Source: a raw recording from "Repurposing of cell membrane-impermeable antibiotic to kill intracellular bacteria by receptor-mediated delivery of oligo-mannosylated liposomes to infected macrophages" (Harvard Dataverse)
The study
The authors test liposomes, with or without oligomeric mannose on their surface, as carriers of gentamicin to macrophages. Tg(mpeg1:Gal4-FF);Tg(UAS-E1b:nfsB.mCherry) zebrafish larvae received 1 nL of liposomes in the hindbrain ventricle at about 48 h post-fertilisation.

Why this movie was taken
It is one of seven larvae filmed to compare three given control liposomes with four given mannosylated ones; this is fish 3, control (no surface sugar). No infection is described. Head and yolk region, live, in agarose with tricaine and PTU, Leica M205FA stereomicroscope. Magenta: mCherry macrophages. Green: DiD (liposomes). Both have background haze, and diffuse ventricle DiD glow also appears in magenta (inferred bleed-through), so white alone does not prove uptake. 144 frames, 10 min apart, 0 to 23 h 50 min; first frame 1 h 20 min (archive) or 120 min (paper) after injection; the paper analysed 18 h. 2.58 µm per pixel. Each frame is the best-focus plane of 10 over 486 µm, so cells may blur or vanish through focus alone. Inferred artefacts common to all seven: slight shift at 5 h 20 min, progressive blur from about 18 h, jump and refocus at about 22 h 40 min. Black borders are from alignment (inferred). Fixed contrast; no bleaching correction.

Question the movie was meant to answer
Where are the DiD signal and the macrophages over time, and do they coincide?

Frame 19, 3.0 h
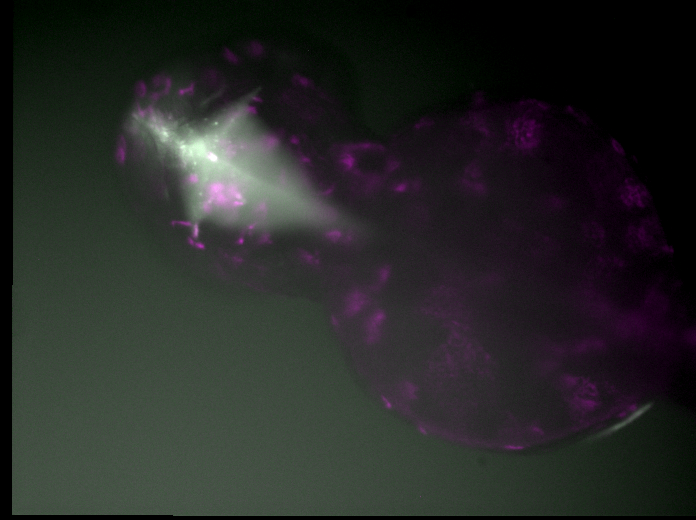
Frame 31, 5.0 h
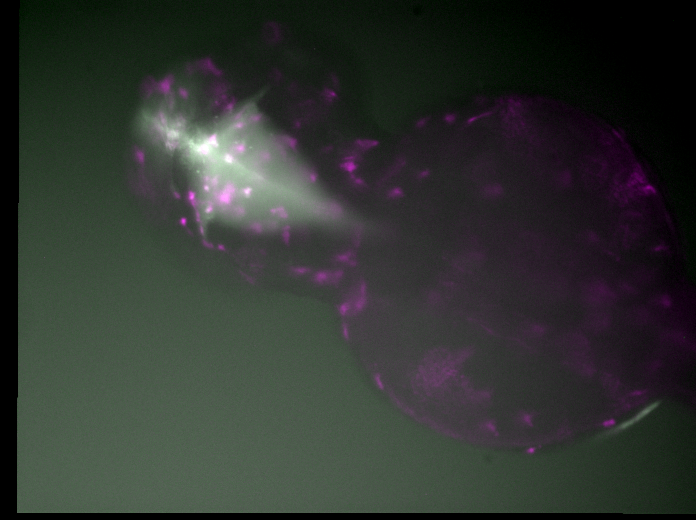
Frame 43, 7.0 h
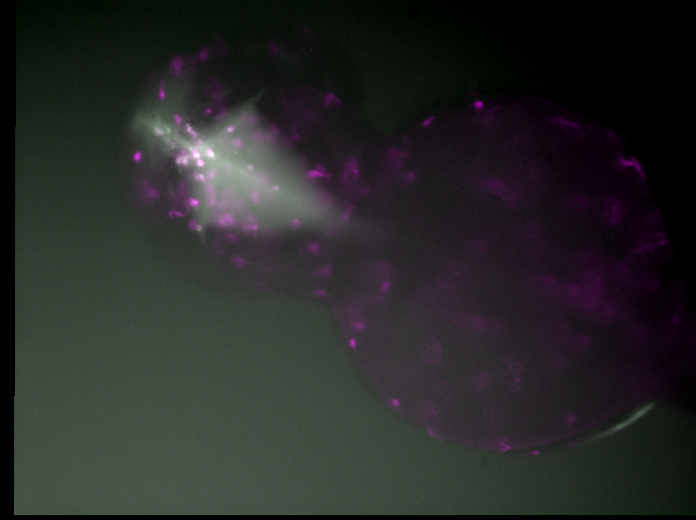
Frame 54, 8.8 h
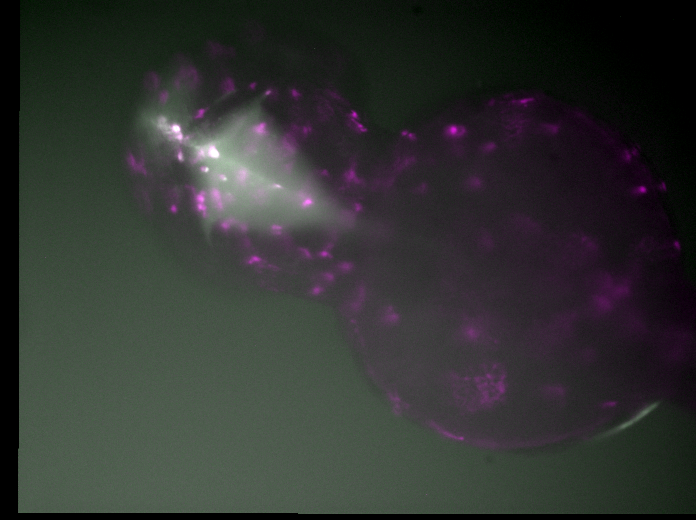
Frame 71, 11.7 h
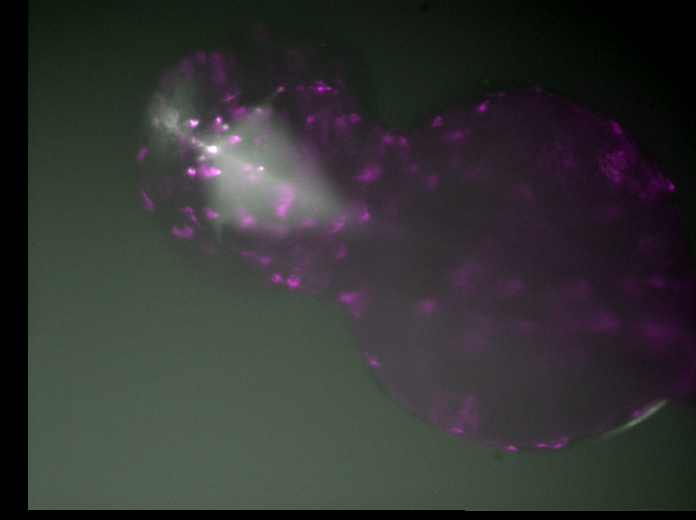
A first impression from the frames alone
A double-positive body leaves one lateral half, goes trunkward along the midline, pauses for hours, then reverses forward. Seen: one body moves trunkward, pauses from about 6.8 to 9.5 h, then returns some 75 µm forward by 11.7 h with short reversals. Passive settling or one-way fluid transport does not easily give this. Inference: a loaded macrophage is shuttling over the lining or roof, so cargo is carried locally rather than exported. The cause of the reversal is unknown.

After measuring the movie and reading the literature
Likely loaded macrophage pauses, then reverses along midline
In one of six zebrafish larvae examined, a spot that is probably a liposome-carrying macrophage stayed fixed to the midline of the hindbrain ventricle for about three hours and then moved back towards the front, by about 47 µm on unambiguous tracking and about 100 µm if two less certain links are accepted.

This concerns one body in one larva, and no verified repeat was found in five other movies. The full z-stacks that would settle its identity were not available; each frame is one selected plane.

Liposomes were injected into the hindbrain ventricle, and a macrophage that has taken them up should carry both mCherry and DiD. The body does carry both: at matched DiD brightness its mCherry/DiD ratio is 1.96 against 0.78 for faint midline DiD features. The ratio is not constant, however, and falls as DiD brightens.

The strongest part is the middle of the track. Between about 6.2 and 9.5 h the spot kept its place along the midline (3.7 µm SD over frames 43-58) while the whole ventricle drifted trunkward. It then moved forward, against the drift. In frames 39-64 none of 26 links had a second DiD peak within reach, so the pause and the first 47 µm of return are well supported. The full return of about 103 µm depends on links at frames 65-66, where dimmer rival peaks lie nearby, just after an mCherry-rich, DiD-poor cell had overlapped the spot. There was one opposite step of about 24 µm.

The beginning is weaker than first described. The body that left the lateral half resolves at frame 36 into two double-positive spots. The traveller is the dimmer, and the nearer, brighter spot would have been the simpler choice. Two overlapping cells, a division or a fragment are all possible.

Shared movement is unlikely. During the return no linked DiD neighbour moved with the body (0 of 4 for frames 58-60, 0 of 3 for 64-68), though 2 of 9 mCherry neighbours moved forward by about half as much. Free bare puncta were hardly testable during the outward run.

The best explanation is ordinary crawling of a loaded macrophage with a long attachment, at about 0.7. Speeds of 2-3 µm/min fit those published for zebrafish brain macrophages (PMC9503817), and macrophages on ventricular linings are known in mouse (PMC7758622). Attachment, roof or floor, the cause of the reversal, and local retention of cargo are untested.

The midline might be a track for such cells. This body kept within about 5 µm of the DiD ridge for five hours, but once it was removed only 2 independent-looking midline detections remained before frame 66, so this stays speculation.

The dataset record does not mention the event; the paper could not be read. What is left as new is a single measured pause and reversal, of a known kind of behaviour.

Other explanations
1. Identity exchange. FOR: doublet at frames 36-38 with a brighter rival, overlap at 63-64, two rival peaks at 66. AGAINST: no second DiD peak in 26 of 26 links for frames 39-64. Lateral origin: undecided. Pause and first 47 µm of return: about 0.1. Full 103 µm: about 0.2.
2. Tissue drift or registration. AGAINST: smooth and trunkward, opposite to the return. Rejected as the cause.
3. CSF flow or debris, including a double-labelled fragment. FOR: small, dim, confined to a line. AGAINST: 3 h tissue-locked pause; DiD neighbours do not share the return. Few neighbours are linkable, and free bare puncta are hardly sampled during the outward run (n = 1). About 0.12.
4. Bleed-through from a bare clump. AGAINST: ratio 1.96 against 0.78 at matched DiD. FOR: the ratio drops to 1.50 when DiD is bright; gamma 0.9 display data. About 0.03.
5. Best-focus selection. Each frame is one of 10 planes. It could hide the true cell and show another at a similar place, and it explains brightness dips; it does not itself move a spot sideways. It remains part of rival 1.
6. Division or fragmentation at frames 35-37. Possible (about 0.2) for the doublet; overlap of two cells at least as likely; intensities too variable to decide.

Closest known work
Nearest opened: PMC9503817 (passages). Same: live tracks of macrophages in zebrafish larval brain at about 0.5-4 µm/min. Differs: stab wound, no liposome cargo, no ventricular midline or pause-return in the passages read. Left as new: one double-positive body that holds the hindbrain midline for about 3 h and reverses.
PMC7758622 (opened, passages): mouse epiplexus, supraependymal and free-floating ventricular macrophages that can cross ventricular walls in slices. Differs: mouse, no cargo.
PMC4631785 (opened, passages): zebrafish mpeg1 macrophages clustering round fungal spores after injection. Differs: infection, clustering.
PMC6395062 (opened, passages): origin of the fourth-ventricle roof at the dorsal midline, a possible substrate; no macrophage passage found.
PMC7390642 (opened, passages): Toxoplasma and macrophages in the hindbrain ventricle; no such track found.
PMC6746390 (abstract only): "shuttling" there means transfer of conidia between neutrophils and macrophages.

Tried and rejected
The first trackers left the spot at frame 66 for a faint midline feature and missed the known case, so their zeros do not count. The re-tuned linker recovers it (56 µm reversal, frames 35-71), but its hits in fish 5 and 7 could not be verified by eye. Midline kymographs suggested streaks in fish 1 and 6; montages gave no single continuous body. Midline enrichment was dropped as independent support after removing the tracked body. Constant ratio was tested and not confirmed. Drift was rejected as the cause; bleed-through and focus alone are unlikely causes of the displacement.

